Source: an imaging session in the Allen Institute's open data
# Cells that answer after the picture has gone: layer 2/3 of visual cortex in a running, well-trained mouse

In this patch of primary visual cortex, the strongest responses to a familiar, repeating picture come while the screen is blank. One cell stays quiet through a picture, then bursts a tenth of a second after it disappears. It does so hundreds of times, and for that picture only. Half of the picture-driven cells work on this late schedule. They do not tire with repetition, and the strongest of them fade when the mouse stops running. When the picture changes, the lead passes to neighbours that respond while it is on. Three late cells also produce half of the calcium transients seen on a blank screen after the task.

All this comes from one session in one mouse, and several findings rest on a handful of cells.

## The circuit and the experiment

Excitatory neurons in layer 2/3 of visual cortex combine input from layer 4, from each other and from other areas, and send the result to higher visual areas. Local inhibition keeps their firing sparse. Somatostatin interneurons inhibit them, and VIP interneurons can release them by inhibiting the somatostatin cells. Only excitatory cells were recorded here, so what I say about inhibition is inference.

The cells lay 175 micrometres deep in a four-month-old female and carried the calcium indicator GCaMP6f. Of 81 outlined cells I kept 78, dropping two at the field's edge and one probable dendrite. Response sizes are percentage changes in fluorescence, and weak firing goes unseen. The neuropil, the mesh of axons and dendrites between the cells, gives a separate, pooled signal.

For an hour, a picture flashed for 250 ms, followed by 500 ms of grey. It repeated until another replaced it, and the mouse earned water by licking at the change. About one flash in 25 was omitted. Five minutes of grey came before and after the task, and a 30-second film then played ten times. The mouse had met these pictures, which I number 1 to 8, in 21 earlier sessions.

She was a fast, impatient performer. She ran for 82% of the hour, with a median speed of 37 cm/s, and often licked too early, including on 9 of 26 sham changes. She caught 86% of real changes in the first 54 minutes, typically licking after 0.40 s. She then caught only 3 of the last 26.

A little screen light leaked into the microscope. It confirmed that picture times and recording agree to within one 32 ms frame, and it has been subtracted from the responses below.

## 1. Half of the picture-driven cells fire in the gap

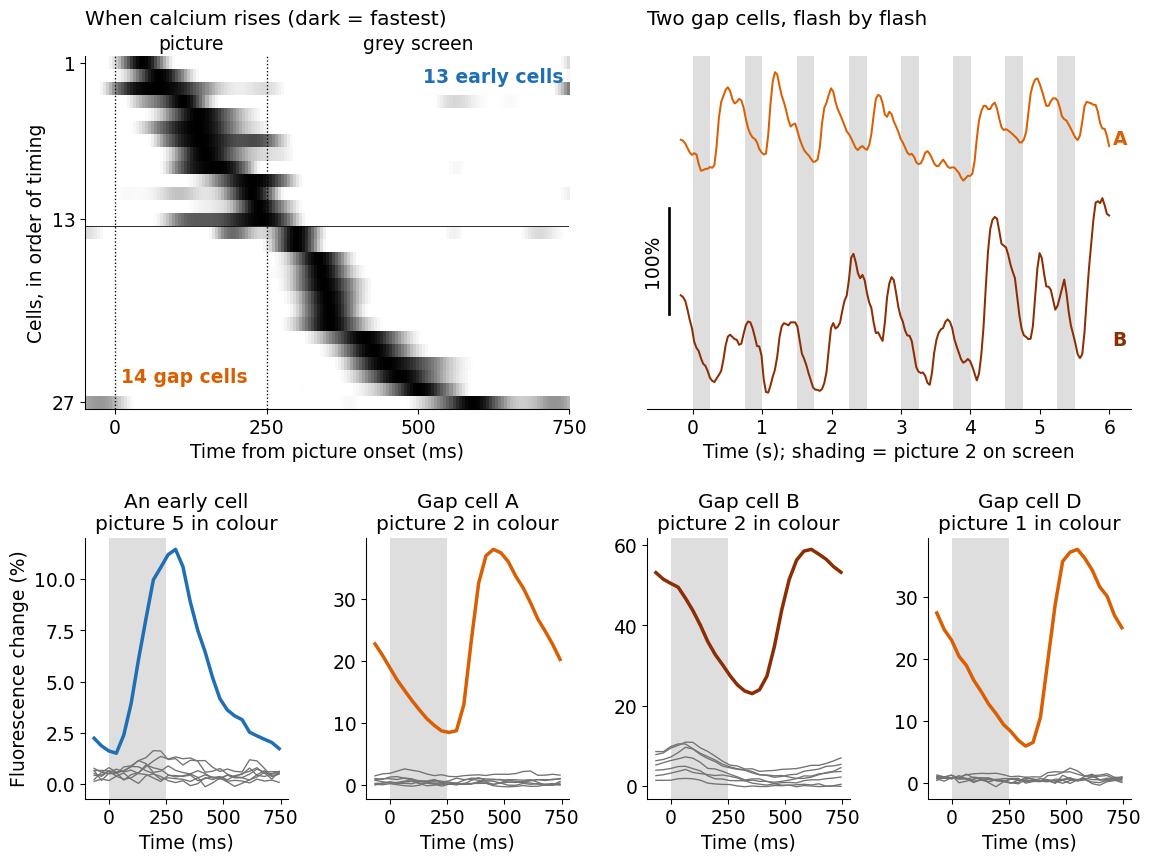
Twenty-seven of the 78 cells (35%) had a response locked to at least one picture. Thirteen, which I call early cells, rose fastest while the picture was on, at a median of 140 ms after its onset. Fourteen, the gap cells, rose fastest between 300 and 590 ms, when the screen was grey again. The names divide a continuous range, but each cell's place in it was stable: its timing in two separate halves of the trials correlated at 0.99.

Over all flashes, most of them repeats, gap cells supplied 71% of the summed response. The excess came from three cells, labelled A, B and D in the figure, which rose by 29%, 36% and 32% on average. Without them the two groups were level. The best early cell rose by 13%. In the average traces of A, B and D, the fall during the picture is calcium draining from the previous burst.

Both groups were selective. In 22 of the 27 cells, no second picture gave even half the best response, and in A, B and D the runner-up gave about 5% or less. These three responded clearly to 51–69% of the flashes of their picture, against 8% for the median picture-driven cell. Most gap cells are therefore not signalling a general "picture off", and their preferences were spread across the pictures.

The neuropil cannot be the source of this signal, because it rose during the picture, peaked near 320 ms and fell through the rest of the gap. That also limits the claim. Gap responses dominate these cell bodies, but not the tissue as a whole.

Six gap cells, preferring four different pictures, rose within the same narrow window, 85–105 ms after the picture ended. They are probably responding to its removal, since a return to grey is itself a patterned stimulus, the negative of the picture. Six others came later, 165–340 ms after the end, which would better fit a rebound from inhibition or recurrent excitation. With only one flash duration, I cannot separate these possibilities. Offset responses have been noted in this task (Garrett et al., 2020, eLife). Late, orientation-selective responses also follow brief gratings in mouse layer 2/3 (Funayama et al., 2015, PLoS Biology).

## 2. Firing in the gap carries the picture's identity

Activity in the middle of the gap identified the preceding picture on 46% of held-out flashes, where chance is 12.5%. Activity during the picture did about as well. Running, pupil size, licking and brain motion together gave only 14%.

Just before the next flash, accuracy was still 37%, and it dropped to 16% without the gap cells. Most of that late information is lingering calcium, however. Counting only fresh activity, accuracy was 36% in the middle of the gap and 19% at its end.

The trace is carried by brief bursts in succession. Picture 2 drove one early cell at 225 ms, then A at 355 ms, B at 470 ms and a fourth cell, C, at 500 ms. The order suggests a chain in which each cell triggers the next, but the evidence is against it. From flash to flash, the four cells' response sizes were barely related, with correlations of 0.15 or less once behaviour and slow changes were allowed for. When A failed during running, B still gave more than half of its usual response. They more probably draw on a common input with different delays.

Such a trace could help the mouse compare one picture with the next, but I found no sign that she used it. Gap responses just before a change were no larger on hits than on misses, although there were only 22 misses to compare.

## 3. Early cells mark a change, and gap cells do not adapt

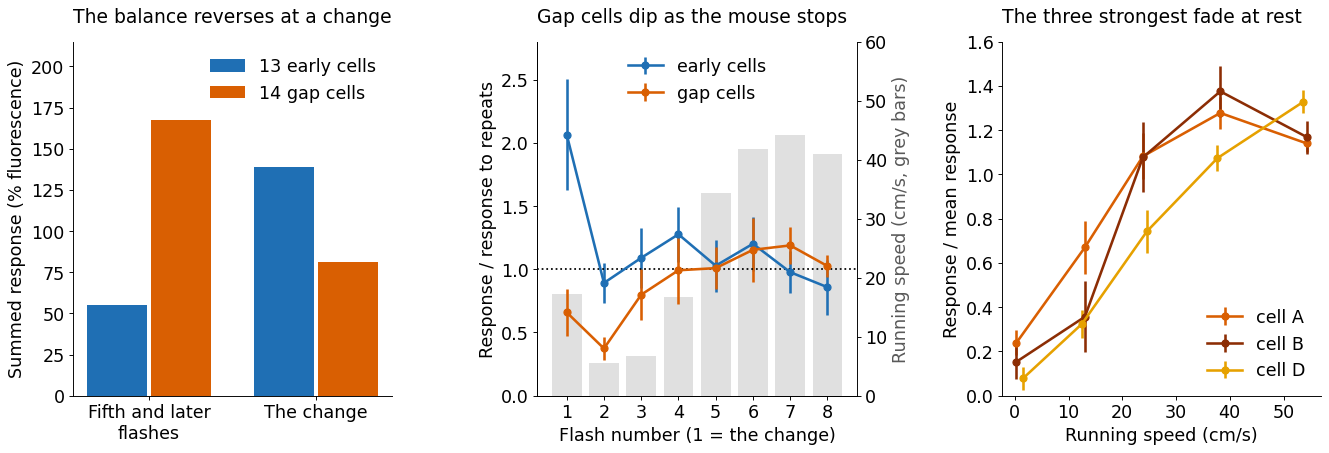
Early cells responded more to a new picture than to its fifth and later flashes. The median ratio was 1.9, and it exceeded one in 10 of 13 cells. The two strongest responded about five times as much, and one averaged 60%, more than any gap cell. The advantage was gone by the second flash, 750 ms later. The neuropil's early response was 2.8 times larger at a change.

Gap cells gave a median ratio of only 0.5, so at a change their share of the summed response fell to 37%. They recovered by about the fourth flash and then held steady beyond the twentieth.

Part of this contrast is behaviour. At a change the mouse typically still ran at 32 cm/s during the picture, but had stopped by the middle of the gap. On the 36 changes that she ran through without licking, the gap cells' ratio was 0.9 and the early cells' 1.7, too few trials to separate the groups. The neuropil's response still more than doubled, so the early boost needs neither licking nor reward.

The early cells behave as expected if their input synapses weaken with use, so that a new picture finds fresh ones. Hu et al. (2021, PLoS Computational Biology) proposed this as the memory behind the task. The gap cells may take a different input, or their inhibition may weaken along with their excitation.

Tired synapses should partly recover during an omitted flash, and the mouse behaved accordingly. She began licking at the returning picture 35% of the time, against 13% for ordinary repeats. The neural evidence is weaker. Early cells showed no clear boost (median ratio about 1), and the neuropil's early response grew by about 40%, far less than at a change.

## 4. The strongest gap responses fade when the mouse stops

The gap cells' slow start after a change looks like a build-up with repetition, but most of it follows the pause to drink. On the second and third flashes, gap responses were 0.23 of normal when she was licking. They were 1.2 of normal when she ran on without licking. B may truly build up, since it gave only 0.3 of its usual response on seven changes that she ran through.

Long after a change, gap responses were also small when she stood still, a median of 23% of their size during fast running. Twelve of 14 cells fell. Cells A, B and D dropped to 20%, 12% and 6%, and their responses grew with speed, as the right panel shows. Identification of the picture from the gap fell from 53% during running to about 25% at rest. Early cells went both ways.

Such stillness was rare, however, and came mostly in the last 15 minutes. For A and B, 58 of 69 stationary flashes fell in one 45-second pause, when she kept licking and her pupil shrank. Within single runs of a picture, with licking, pupil and brain motion allowed for, running clearly helped A and D. It did not help gap cells as a class, and one strong cell went the other way.

Release from inhibition is a plausible mechanism. In other mice viewing familiar pictures, VIP cells ramp up between flashes and fall when a picture appears (Garrett et al., 2020). They are also favoured by running and low contrast, whereas somatostatin cells prefer high contrast (Millman et al., 2020, eLife). A grey screen in front of a running mouse may therefore be a moment of weak somatostatin inhibition. My guess is that this opens a window, and that the picture just seen determines which cell fires in it.

## 5. Three late cells treat an omitted picture differently

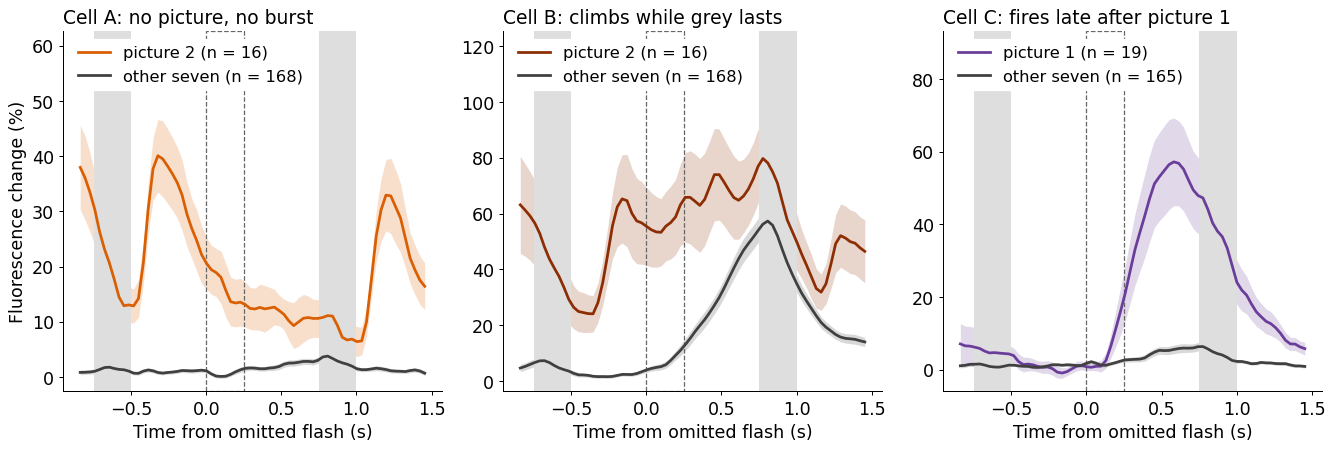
If gap cells were anticipating the next picture by keeping time, they should burst on schedule after an omitted flash, marked by the dashed box. As a group they gave no such response. Cell A skipped its burst when the picture was skipped, and it responded after the very first flash of a run.

Six of the 78 cells did become more active during omissions, although two barely rose and two others may be dendrites. B alone supplied 58% of their summed rise. It responded on 60% of omissions, climbing until the next picture cut it off. The rise averaged 37% during running and 8% at rest.

This resembles a signal of surprise, but B was just as active when there was nothing to expect. During running late in the session, its fluorescence averaged 70% above baseline on continuous grey. It averaged 72% during runs of picture 2, and only 3% during the other seven pictures. B is best described as a cell that fires on grey and is suppressed by pictures. Its apparent preference for picture 2 may simply be a quick escape from that suppression. Electrode recordings likewise find that visual cortical firing ramps through omissions without marking the expected moment (Nitzan and Buzsáki, 2025, Science Advances).

Cell C is the surprise. It was silent in ordinary gaps after picture 1. When picture 1 was omitted, however, it rose by 51%, against 4% for omissions of the other pictures (p = 0.006). It responded on 11 of 19 such omissions, spread over eight separate runs and always while the mouse ran. The rise began about 150 ms after the picture was due, or 650 ms after the screen was last anything but grey.

So C's firing depends both on which picture was showing and on its failure to return. A cell reporting a specific failed prediction would do this. So would a slow rebound that the next flash normally interrupts, and I favour that simpler account. This is one cell on 19 trials.

## 6. A few gap cells dominate activity on a blank screen

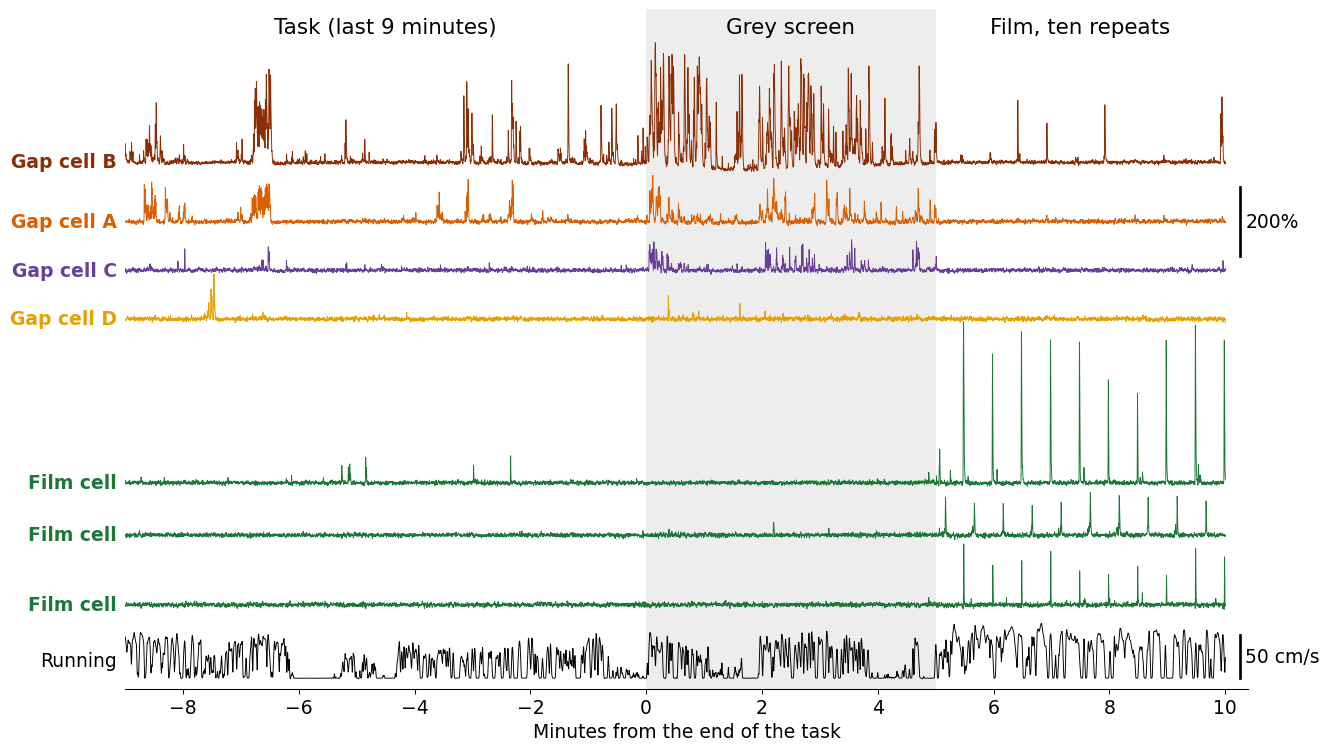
On continuous grey, most of the population was close to silent. Before the task, 62 of the 78 cells produced no clear calcium transient in nearly five minutes, and B produced 72% of all transients. After the task, 30 cells were still silent. The three most active were B, A and C, the three gap cells of picture 2. Together they produced 52% of the transients, mostly during running.

Their traces correlated at 0.22–0.33, against almost zero for a typical pair, although they were not adjacent. Allowing for running and pupil size left only 0.08–0.18. They also did not replay their order. A led B by 115 ms after picture 2, but on grey neither led.

The simplest explanation is that these three sit close to threshold and receive a common drive related to running. D and most other gap cells fired little on grey. Cell A was silent before the task and active after it, but this need not be learning. The resting brightness of A, B and C rose by 29–45% over the session, against 6% for a typical cell, so drifting into focus may have raised their share.

## 7. Some cells that ignore the pictures respond strongly to a film

Nineteen cells followed the film reproducibly, most at one or two moments in its 30 seconds. Only five of them were among the 27 picture-driven cells, about the overlap expected by chance. Nearly half of all cells followed neither.

Five film cells had average peaks above 60%, the largest average response to a change of picture. The strongest reached about 390% and fired on all ten repeats, whether the mouse was running or still. It had no reliable response to any of the eight pictures. Meanwhile B fell from 27 transients a minute on grey to about two during the film, as expected of a cell suppressed by visual structure.

Narrow tuning is the likeliest reason, since a moving film offers far more features than eight stills. Familiarity may add to it, because trained pictures recruit fewer excitatory cells than new ones (Garrett et al., 2020). So may a change of state or focus. The film came last, and cells that ignored the pictures had already tripled their rate of transients in the task's final ten minutes.

## 8. Over the hour the pooled response halves, while cells keep their roles

The neuropil's response to repeated pictures fell from 1.9% to 1.2% to 0.8% across successive 20-minute periods, counting only fast running without licking. The first drop occurred for all eight pictures, while speed, pupil size and hit rate were essentially unchanged. The response partly recovered in the final ten minutes. The response to changes fell by about 40% over the hour.

The cell bodies did not fade together. Between the first and last periods, eight of the 27 at least doubled their response, five lost at least half, and the total did not fall. Between the two halves of the hour, 24 kept their best picture and 26 stayed on the same side of the boundary between early and gap cells.

Some of these gains and losses are probably optical. The field slid sideways by an eighth of its width during the session, and changes in resting brightness suggest that it also moved in depth. The eye's position shifted late as well. Focus does not readily explain every case, however. The strongest early cell fell from 25% to about 1% within 20 minutes while its resting brightness held steady. Slow habituation of the input is a reasonable guess, although the neuropil's late recovery suggests that the mouse's state matters too.

## What this says about the circuit

In this field, which cell fires says which picture was shown, both during the picture and after it. Early cells tend to emphasise that the picture is new. Gap cells report what has just been there, however often it has been seen, and the strongest do so mainly while the mouse runs. At least one of them is really a cell of the blank screen, whose selectivity may come from how long each picture silences it. Varying the length of the flash and of the gap would show which late bursts follow the picture's end, which follow its start, and whether cell C is waiting for anything.

